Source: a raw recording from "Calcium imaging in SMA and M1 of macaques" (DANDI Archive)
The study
The authors image calcium in projection neurons in deep layers of the supplementary motor area (SMA) and primary motor cortex (M1) of four rhesus macaques, at rest or during an arm-reaching task, to compare activity between conditions and test for synchronous or sequential firing.

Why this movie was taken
It is one of many recordings in that collection, here M1 of an awake 4-year-old male (macaque U) at rest, with no task or stimulus. AAV-delivered GCaMP6f, mainly in projection neurons, brightens as calcium rises with firing. A head-mounted one-photon miniscope images through an implanted gradient-index lens. Left: raw fluorescence, mostly out-of-focus glow. Right: same field, dF/F above each pixel's 25th percentile in the clip, diffuse background removed, black 0 to white +1.7% (asinh scale). There, active neurons should appear as bright spots; fine speckle is noise; tissue movement can also outline blood vessels or steady spots. The clip runs 0 to 29.8 s in 150 frames, 0.2 s apart (two raw frames averaged, pixels binned 4x4). The excerpt was placed around one randomly chosen event from the authors' table, and may be uneventful otherwise. Motion and bleaching are uncorrected. Scale not recorded; orientation may be rotated or mirrored.

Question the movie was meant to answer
Do M1 neurons show calcium changes at rest, and if so where, when and how synchronously?

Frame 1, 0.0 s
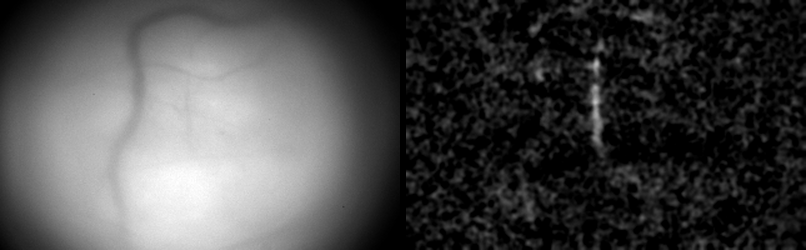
The tissue is deep-layer M1 in an awake, resting macaque. Its projection neurons send motor output to the spinal cord, brainstem and other brain areas, and many keep firing without movement. Each burst opens voltage-gated calcium channels. GCaMP6f binds the incoming calcium and brightens within tenths of a second, then fades over roughly a second as calcium is pumped out, so single spikes may be missed. The recording asks which cells do this spontaneously, and whether they do so together.

Blood vessels share the field: a thick trunk and finer branches show dark in the raw image because haemoglobin absorbs light, against a diffuse glow from labelled neurons and processes out of focus.

At this moment no neuron is convincingly active. The strongest dF/F signal is a narrow, straight streak along a thin vessel in the raw view, much too long for a cell body. It is centred on the vessel with no matching dark edge, so the vessel probably absorbs less, through fewer red cells or a narrower lumen, rather than having slid sideways. A fainter patch lies beside the thick vessel and could be a weakly active cell or that vessel's edge; only its time course can tell. Elsewhere the signal is noise, so any firing is below detection here.

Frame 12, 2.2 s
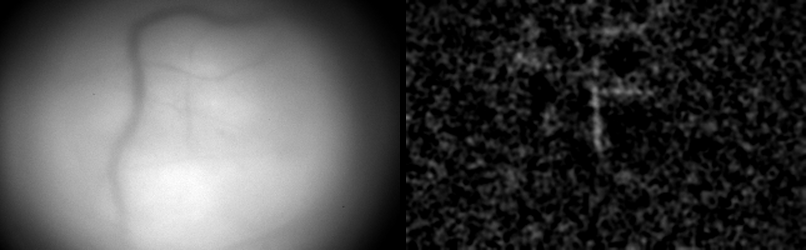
M1 shows no clear neuronal calcium event over these two seconds; its blood is what moves. In the straight thin vessel, bright stretches and dark gaps pass one after another toward its crossing with the curved branch. Passing differences in red-cell content explain this better than a fixed vessel edge or a GCaMP6f transient, which would rise and fade in one place.

A second stream crosses it. A faint patch starts at the inner margin of the thick trunk at 0.2–0.4 s, follows a curved course to the straight vessel by 0.6–0.8 s, skirts it as a side branch at 1.0–1.2 s, and from 1.6 s emerges on the far side. By 2.2 s it is a thin line extending away from the trunk. A stretch poor in red cells, perhaps plasma near a white cell, would look like this in a capillary too fine to see in the raw view.

The doubtful patch from the first note looks vascular too: it lies along the thick trunk, splits into two blobs near 0.8 s, is almost gone by 1.2 s and faintly returns. A weakly firing cell there isn't excluded.

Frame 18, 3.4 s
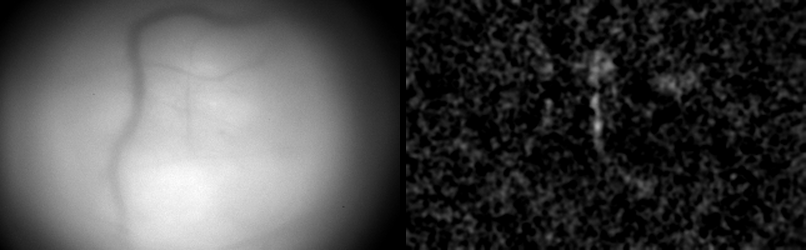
M1's blood supply, not its neurons, still gives the clearest change. The sideways line detaches from the straight vessel by 2.4 s and travels steadily away from the trunk as a short streak. By 3.4 s it has bent slightly, turned fuzzy and faint. GCaMP6f signal from a firing cell should brighten and fade in place, so this is blood flow: a stretch poor in red cells absorbs less light and brightens the capillary as it passes. The tissue behind it turns darker than before, as red cells refilling the capillary would make it.

The straight vessel stays bright overall, but breaks in its outline keep moving toward the crossing with the curved branch, so its red-cell content is changing along its length. A faint oblique extension from its lower end is probably a connected branch.

A rounder patch where this vessel crosses the curved branch is broadest at 3.4 s. It flickered earlier, so it is not yet a convincing neuron.

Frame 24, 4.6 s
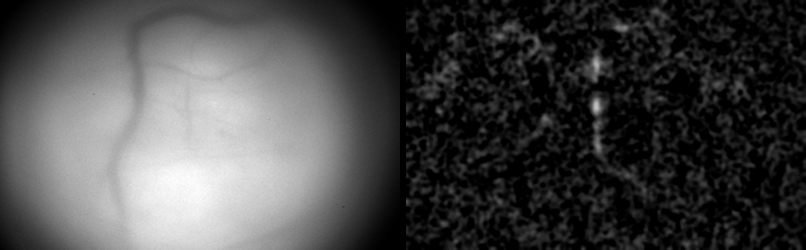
M1's clearest activity is still moving blood, with no neuron firing detectably. The faint patch that left the straight vessel keeps drifting away from the trunk at a steady pace, fading almost to noise by 4.6 s. A darker region follows at a similar pace, clearest and roundest at 4.2 s. One explanation is a slow white cell in a capillary too fine or defocused to see: red cells pack behind it, absorbing light, and few run ahead. That bright-ahead, dark-behind order fits, but the cell itself isn't resolved.

In the straight vessel, bright segments and the gaps between them shift toward its crossing with the curved branch, which sets its flow direction and fits passing differences in red-cell content. Its lower end intermittently continues into the oblique branch, supporting a connection upstream.

The rounder patch at the crossing fades, returns at 4.2 s, then narrows, unlike one GCaMP6f transient. The compact spot at 4.6 s lies on the vessel, so it is probably vascular too.

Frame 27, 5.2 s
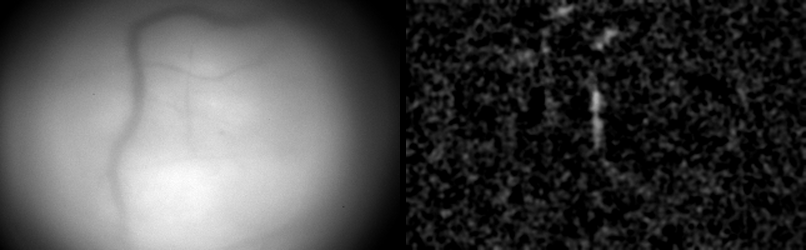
M1's straight thin vessel gives especially clear evidence of moving blood, while no neuron shows a convincing GCaMP6f transient. The patch at its crossing with the curved branch tightens into a short segment, moves steadily past the crossing, and by 5.2 s has turned obliquely away. A firing cell body would brighten and fade in place, so this patch is vascular. It is probably a stretch poor in red cells, and its path follows the flow direction seen in the earlier segments.

Behind it the dark gap widens because the segment leaves while the bright stretch below keeps its upper end in place. By 5.2 s the raw view also shows the vessel darker through and beyond the crossing, as returning red cells would make it.

The earlier drifting patch continues away from both the straight vessel and the thick trunk and is lost after 4.8 s, probably as its capillary leaves focus. Its course therefore gives no sign of draining into the trunk.

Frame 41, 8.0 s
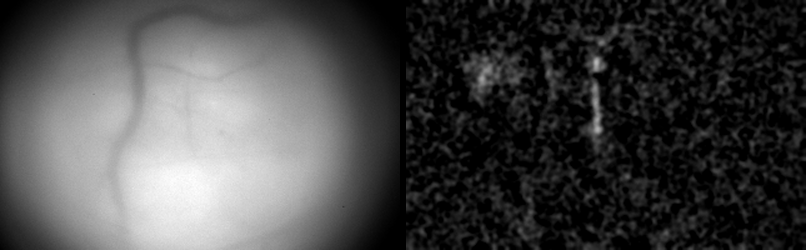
M1 now shows its first candidate for neuronal activity at rest. A diffuse patch, faint at 7.6 s, is clearly brighter by 7.8–8.0 s in tissue beside the thick trunk, on the side away from the straight vessel. It brightens in place, as GCaMP6f would if calcium entered firing cells. It is several times broader than one sharp cell body, which suggests an out-of-focus cell or several labelled processes; lens blur toward the field's rim would also spread it. A vascular cause remains open, because a faint branch from the trunk runs into the patch, so a local change in blood volume could lighten it. A decay over the next second or so would favour calcium.

Flow continues in the straight vessel. The segment that left its crossing with the curved branch moves farther on by 5.6 s and is then lost, while brightness refills the stretch behind it. The faint oblique branch rejoins the lower end at 6.2–6.6 s, so it may supply this vessel. The compact spot just past the crossing at 8.0 s is therefore likely another red-cell-poor stretch.

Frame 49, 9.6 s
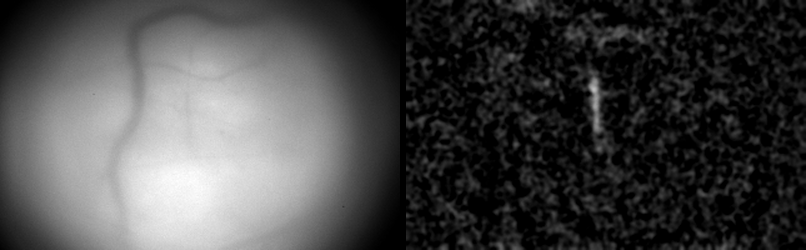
M1's candidate neuronal event now ends roughly as a GCaMP6f transient should. The diffuse patch beside the thick trunk weakens from 8.2 s, is faint by 8.8–9.0 s and is nearly lost in noise by 9.4 s. A rise within 0.4 s followed by roughly a second of fading fits a brief burst: calcium enters, then pumps remove it as the indicator releases it. The patch does not run along the faint branch beneath it, but it lengthens across it and its centre shifts at 8.4–8.6 s before returning. Several processes brightening unequally could do that, and so could a local blood-volume change, so the calcium reading is favoured but not secure. No other patch brightens convincingly with it, so this event gives no evidence of synchrony.

Blood content in the straight vessel keeps changing. The compact spot beyond the crossing moves farther along by 8.2 s and joins the oblique path, where a fuzzy, flickering band follows. This supports the flow direction inferred earlier.

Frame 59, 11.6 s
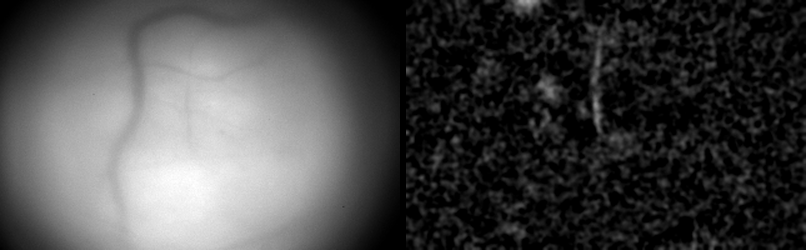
M1 may now have a second active spot at rest, while blood content keeps changing in the straight vessel. A patch at the field edge, just outside the thick trunk's bend, is faint at 9.6 s, bright by 9.8–10.0 s, and still there at 11.6 s after dipping around 11.0 s. It stays in place, as GCaMP6f in a cell firing repeatedly would. Its rise follows the first candidate's fade, so the two are not synchronous. The tissue makes no sideways jump when the spot appears, so movement is an unlikely cause. The spot is cut off by the field edge, though, and lies close to the trunk, so a vascular change cannot be excluded.

In the straight vessel, a bright segment at the curved-branch crossing at 10.0 s passes beyond it by 10.2 s, and a patch lies on the oblique path at 10.6 s. This repeats the earlier sequence and supports the flow direction. By 11.6 s the vessel is darker in the raw view and its dF/F weaker, so red cells are probably returning.

Patches along the trunk from 10.6 s change place and shape between frames. They are probably vascular pulsation or uneven blood content, although the rounder one at 11.6 s needs watching.

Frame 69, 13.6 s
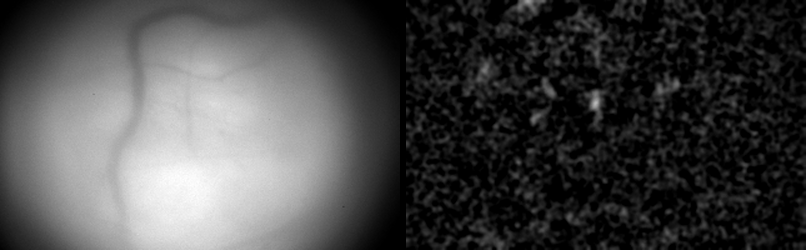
M1's edge spot still behaves like a neuron firing repeatedly. Outside the trunk's bend it strengthens in place around 11.8–12.6 s, then weakens by 13.0–13.6 s without vanishing. Lasting over three seconds, it is too long for one GCaMP6f burst, so calcium is probably renewed by successive bursts, although a change in the nearby trunk could still contribute. A faint patch beyond the trunk, near the first candidate's location, is probably that source weakly active again, but barely exceeds noise.

Blood remains the livelier signal. The straight vessel's outline breaks into beads by 12.0–12.2 s, as alternating red-cell-rich and -poor stretches would look. From 12.4 s a small patch travels steadily away from this vessel, opposite the trunk, along the course the first drifting patch took at 2.2–4.6 s. Two stretches on one path make an unseen capillary there much likelier.

A spot on the vessel before the crossing stays nearly put from 13.0 s and brightens by 13.6 s: slowed blood or an overlapping cell. The rounder trunk patch was gone by 12.0 s and returns as streaks along the trunk, favouring a vascular origin.

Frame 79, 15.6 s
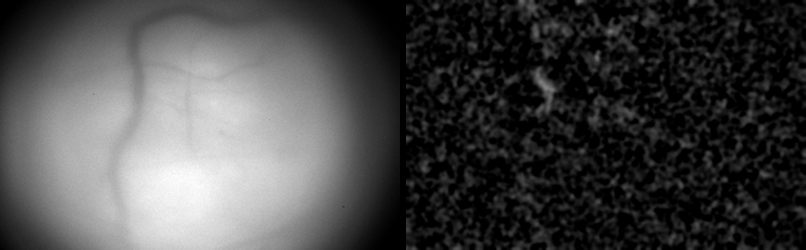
M1's blood flow dominates again, and the spot on the straight vessel turns out to be blood. It stretches toward the crossing with the curved branch by 14.0 s, passes it as a short segment by 14.6 s, and a faint patch lies on the oblique path at 15.0 s. A neuron would fade in place, so I would drop the overlapping-cell option: this was a slow red-cell-poor stretch, following the flow direction inferred earlier. By 15.6 s the vessel is nearly lost in dF/F and distinctly dark in the raw view, consistent with red cells refilling it.

The brightest signal is now a bent streak over the thick trunk. It looked round at 15.2 s, but changed from a long strip to a diffuse patch before that, so pulsation or uneven blood content is likelier than one GCaMP6f transient.

M1's edge spot fades to a trace by 15.2–15.6 s, as calcium clearance after repeated firing would produce, though movement remains possible. The weak signal at the first candidate's site is gone by 14.0 s and may have been noise.

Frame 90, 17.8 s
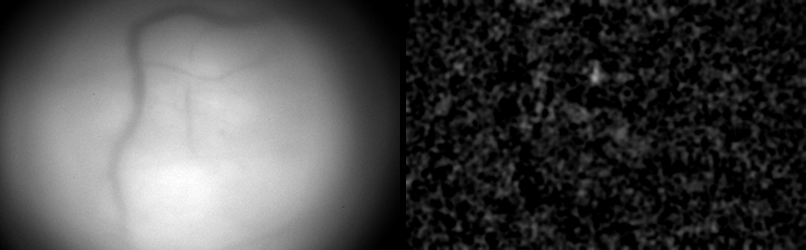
M1's straight thin vessel gives its cleanest view yet of moving blood, and no new neuronal event is convincing. A compact spot appears on the vessel below the curved-branch crossing by 16.8 s, advances steadily at 17.0 and 17.4 s, then covers more distance and elongates to reach the crossing at 17.8 s. A GCaMP6f-filled cell body could look this round, but would brighten and fade in place. The roundness suggests a white cell or short plasma plug, which absorbs little light. The raw view agrees: the vessel is dark below the crossing but interrupted near it, as if red cells follow the spot.

The bent trunk streak is lost by 16.4 s. A broader patch then forms on the trunk and creeps toward its bend until 17.4 s, before nearly vanishing. Such travel favours uneven blood content over the simple pulsation I suggested earlier, although slow flow in an overlying small vessel is possible.

M1's edge spot is now lost in noise, consistent with calcium having cleared.

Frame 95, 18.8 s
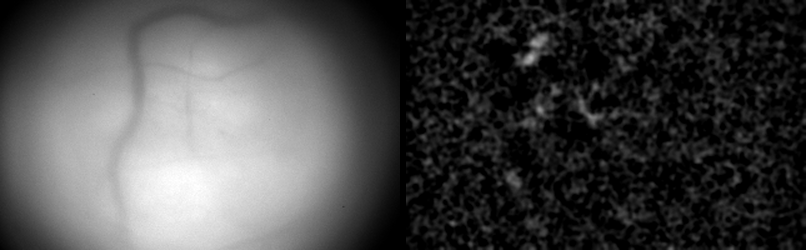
M1's vessels again explain most of the change, and no new neuronal event is convincing. The compact spot carries on through the curved-branch crossing: it is a thin segment just beyond it at 18.0 s, a fainter patch farther along at 18.2 s, then lost. By 18.8 s the raw view shows the straight vessel dark on both sides of the crossing, as red cells following a cell-poor stretch would make it.

The thick trunk is the brightest source. A faint patch on it shifts toward the bend from 18.0 to 18.4 s, tightens there by 18.6 s and becomes two lobes along its outer margin by 18.8 s. Slow travel along the trunk favours uneven blood content over a firing cell, although a cell beside the bend needs a longer time course.

A second cell-poor stretch is arriving. A spot by the trunk's inner margin at 18.0 s reaches the straight vessel along a curved course by 18.4 s, and from 18.6 s lies there as a thin oblique line. This is the course a patch took at 0.2–1.2 s, so the line is probably a fine side branch fed from the trunk side rather than a labelled process.

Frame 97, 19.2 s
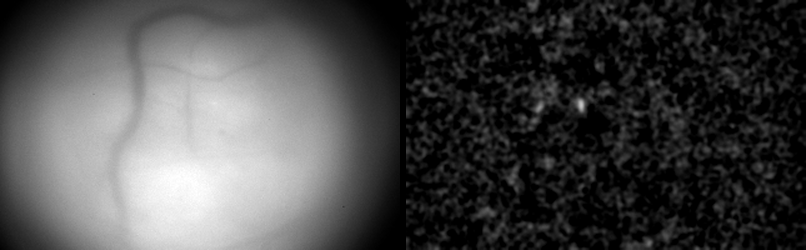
M1's fine side branch beside the straight vessel carries its cell-poor stretch of blood onward. The oblique line's end at the straight vessel is lost by 19.0 s, leaving a patch partway along it. By 19.2 s this has tightened into the field's brightest spot, barely shifting. Seen alone it could pass for a GCaMP6f-filled neuron starting to fire, but it grew out of a patch that had just travelled in from the trunk side, so blood is likelier. The darkening left at the junction fits red cells moving in behind. The stretch may be slowed where the branch bends, or seen along a segment that runs in depth.

The trunk's two lobes merge into one patch at the bend by 19.0 s and vanish by 19.2 s, too fast for an ordinary GCaMP6f decay, so I would drop the cell option there. In the raw view, the straight vessel is dark along a curving course beyond the crossing at 19.0 s, then paler by 19.2 s, so its red-cell content probably keeps changing.

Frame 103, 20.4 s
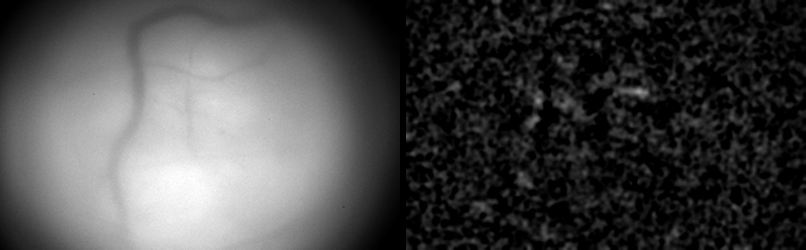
M1's bright spot beside the straight vessel proves to be blood, not a firing neuron. It tilts and shifts toward that vessel by 19.4 s, then stretches into a streak across it by 19.6 s, whereas GCaMP6f in a cell body would fade in place. The side branch on the trunk side therefore feeds blood to the straight vessel and across it.

At 19.8 s the signal splits, as a cell-poor stretch would at a junction. A small part runs along the straight vessel, reaches the curved-branch crossing by 20.0 s and is past it by 20.2 s, in the flow direction inferred before. The larger part continues at less than half that pace on the side away from the trunk, lengthening by 20.4 s, in the unseen capillary that carried patches at 2.2–4.6 and 12.4–14.4 s. The junction drops briefly below its dF/F baseline once the stretch has left, as red cells following behind would make it.

Flickering patches along the trunk are not convincing neurons.

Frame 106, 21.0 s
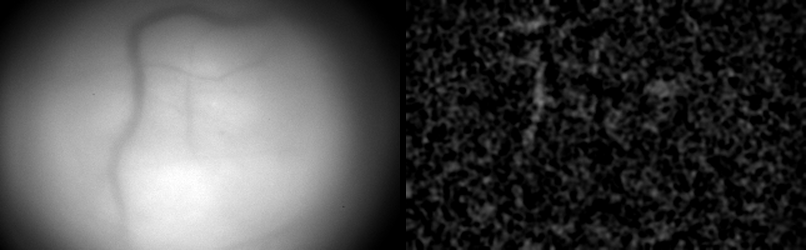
M1's vessels still account for the visible change, with no convincing GCaMP6f transient. The larger cell-poor stretch keeps advancing away from the straight vessel at a nearly steady pace, shortening by 20.8 s and becoming a broad, faint patch farther along by 21.0 s. This travel supports blood flow, and its even pace argues against a cell stuck at the junction. Its spreading could mean that the unseen capillary dips out of focus or that red cells are mixing in.

In the straight vessel, a compact spot just before the curved-branch crossing at 20.6 s is followed by faint patches at the crossing and then beyond it. They are probably another small cell-poor stretch moving in the established direction, though each is close to noise.

The thick trunk brightens from a compact patch at 20.8 s into a long strip along its outer side by 21.0 s. A strip this long that follows the vessel probably reflects pulsation, movement or changing blood content, not a firing cell body; it doesn't establish the trunk's flow direction.

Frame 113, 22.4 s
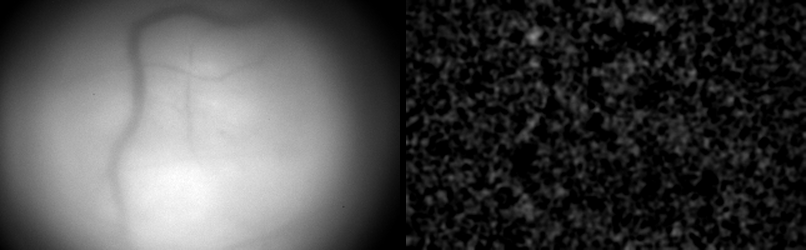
M1 shows no new neuronal event; its blood vessels still account for the visible change. The broad cell-poor patch sharpens into an oblique streak by 21.2 s, then moves a little farther from the straight vessel as a shrinking spot and is lost by 22.0 s. Its tightening after spreading makes simple dilution by red cells less likely than I suggested; a capillary dipping out of focus and back is one possibility.

The straight vessel falls below its dF/F baseline, and by 22.4 s the raw view shows it dark on both sides of the curved-branch crossing, as a well-filled column of red cells would. A faint patch lingers in the side branch near the junction, but no clear stretch passes through.

The trunk's long strip breaks into beads, is mostly gone at 21.6 s, returns at 22.0–22.2 s and collapses to a spot at the bend. Recurrence in the same place favours pulsation or tissue movement over firing; that spot needs a longer time course.

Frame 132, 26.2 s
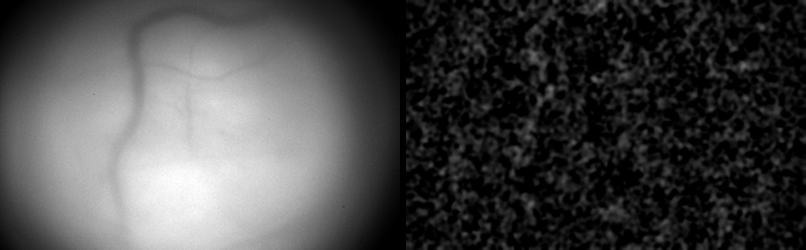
M1 shows two brief events in this interval, the later one its most neuron-like so far. At 22.8 s a diffuse patch flashes in tissue outside the trunk, nearer the field edge than the first candidate and about as strong. It rises within 0.4 s, stays in place and fades to a trace by 23.6 s, as GCaMP6f would after a burst, though its breadth suggests defocused cells or processes and a blood-volume change remains possible.

Then, in the bright tissue well below the straight vessel, a compact spot appears at 25.4 s, peaks at 25.6 s and halves within about half a second. It coincides with a small steady bright spot in the raw view, as a labelled cell body would look, and the tissue moves far too little to produce it. This is probably a neuron firing briefly; the oblique streak at the nearby field edge at 25.0 s is a separate vessel.

The thick trunk still brightens in changing patches, including one with a long tail on its lower course at 23.6 s, which fit pulsation, movement or uneven blood content better than firing. The straight vessel and side branch stay dark in the raw view, so red cells probably still fill them.

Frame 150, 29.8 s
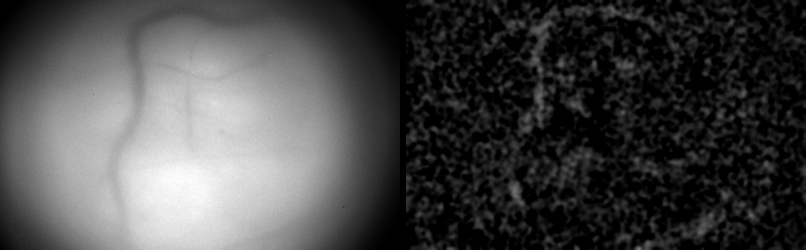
M1 ends the clip with no new convincing neuronal event, and its blood vessels still dominate. The thick trunk's bright patches change place and shape: a round spot low on it at 26.8 s is absent at 27.4 s, a beaded line occupies its lower course at 28.0 s, and two separate patches lie higher up at 28.6 s. By 29.8 s its outline is faintly bright over much of its length, together with an oblique band at the far field edge, where the raw view hints at another vessel. Signal in both vessels at once favours pulsation or movement over synchronous firing. The straight vessel, now well filled, still passes faint cell-poor stretches, such as the spot at its crossing at 28.0 s.

The event below the straight vessel fades to a trace by about 27 s, as calcium clearance would produce. A broad haze near there at 29.8 s is too weak and late to judge. Weak patches near the side branch may be blood.

Overall, that spot at 25.4–27 s, compact and lying on a steady bright body, is the best evidence of firing at rest; nothing here demonstrates synchrony.

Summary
Deep-layer M1 projection neurons carry motor output. When they fire, calcium enters and GCaMP6f brightens in place, then fades over about a second as calcium is cleared. Blood crosses the same tissue, and its haemoglobin absorbs light, so vessels look dark and stretches poor in red cells probably brighten. Such masking can rival real activity signals (PMC12119086).

Blood dominated this clip. The straight thin vessel began bright in dF/F while faint in the raw view, then darkened gradually between about 10 and 20 s, as red cells probably refilled it. Bright stretches ran along it throughout, all toward its crossing with the curved branch; the clearest passed at 4.6–5.2, 10.0–10.6, 13.6–15.0 and 16.8–18.2 s. A second stream left the straight vessel on the side away from the trunk, carrying stretches at 1.6–4.8, 12.4–14.6 and 19.6–22 s. The first and third could be followed from the trunk's margin through a fine side branch. The thick trunk flickered repeatedly.

Neuronal candidates were few: a diffuse patch beside the trunk (7.6–9.4 s), an edge spot (about 9.6–15 s), a second diffuse patch nearer the field edge (22.6–23.6 s) and a compact spot in the bright tissue below (25.4–27 s).

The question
The movie answers this only partly. M1 probably shows calcium changes at rest. The best evidence is the compact spot: it peaks 0.4 s after its start, halves in about half a second, stays in place and sits on a steady bright body like a labelled cell. The edge spot, strongest near 10.0–10.4 and 11.8–12.6 s, could reflect repeated firing and is not explained by tissue shift, but it is cut off by the edge and close to the trunk. The two diffuse patches have transient-like time courses, but they are broad, and the first overlies a faint vessel. The four start separately, near 7.6, 9.6, 22.6 and 25.4 s, so I saw no synchrony. With so few events, and weak activity hidden by noise, synchronous or sequential firing cannot be excluded.

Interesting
1. The straight vessel passes from red-cell-poor to well filled over about 10 s (compare 8 and 20 s), while flow keeps its direction. Capillary red-cell supply may fluctuate at rest. I am confident that it came to absorb more light, as the change is centred on the vessel, but not of the cause. Labelled plasma and fast line scans could separate red-cell content from diameter changes.

2. The stretch from the side branch divides at the straight vessel (19.6–20.4 s): a small part runs quickly past the crossing, while the larger part moves steadily on the far side at less than half that pace. The 1.6–4.8 s stretch in this capillary was followed by a dark band, as a white cell with red cells packed behind it might be; white cells do appear as moving gaps in nailfold capillaries (PMC7763965). The travel is convincing, the cell type a guess. Labelled leukocytes, imaged faster, would test it.

3. The trunk's patches tend to drift slowly toward its bend, at roughly half the straight vessel's pace, on top of a flicker near two per second that the whole field shares. The flicker is probably the heartbeat, although this frame rate could disguise a faster rhythm. The drift could be uneven blood in the trunk or in a small vessel over it, with low confidence. Motion correction with pulse records, plus reflectance at a haemoglobin-absorbing wavelength, would separate movement from blood volume.

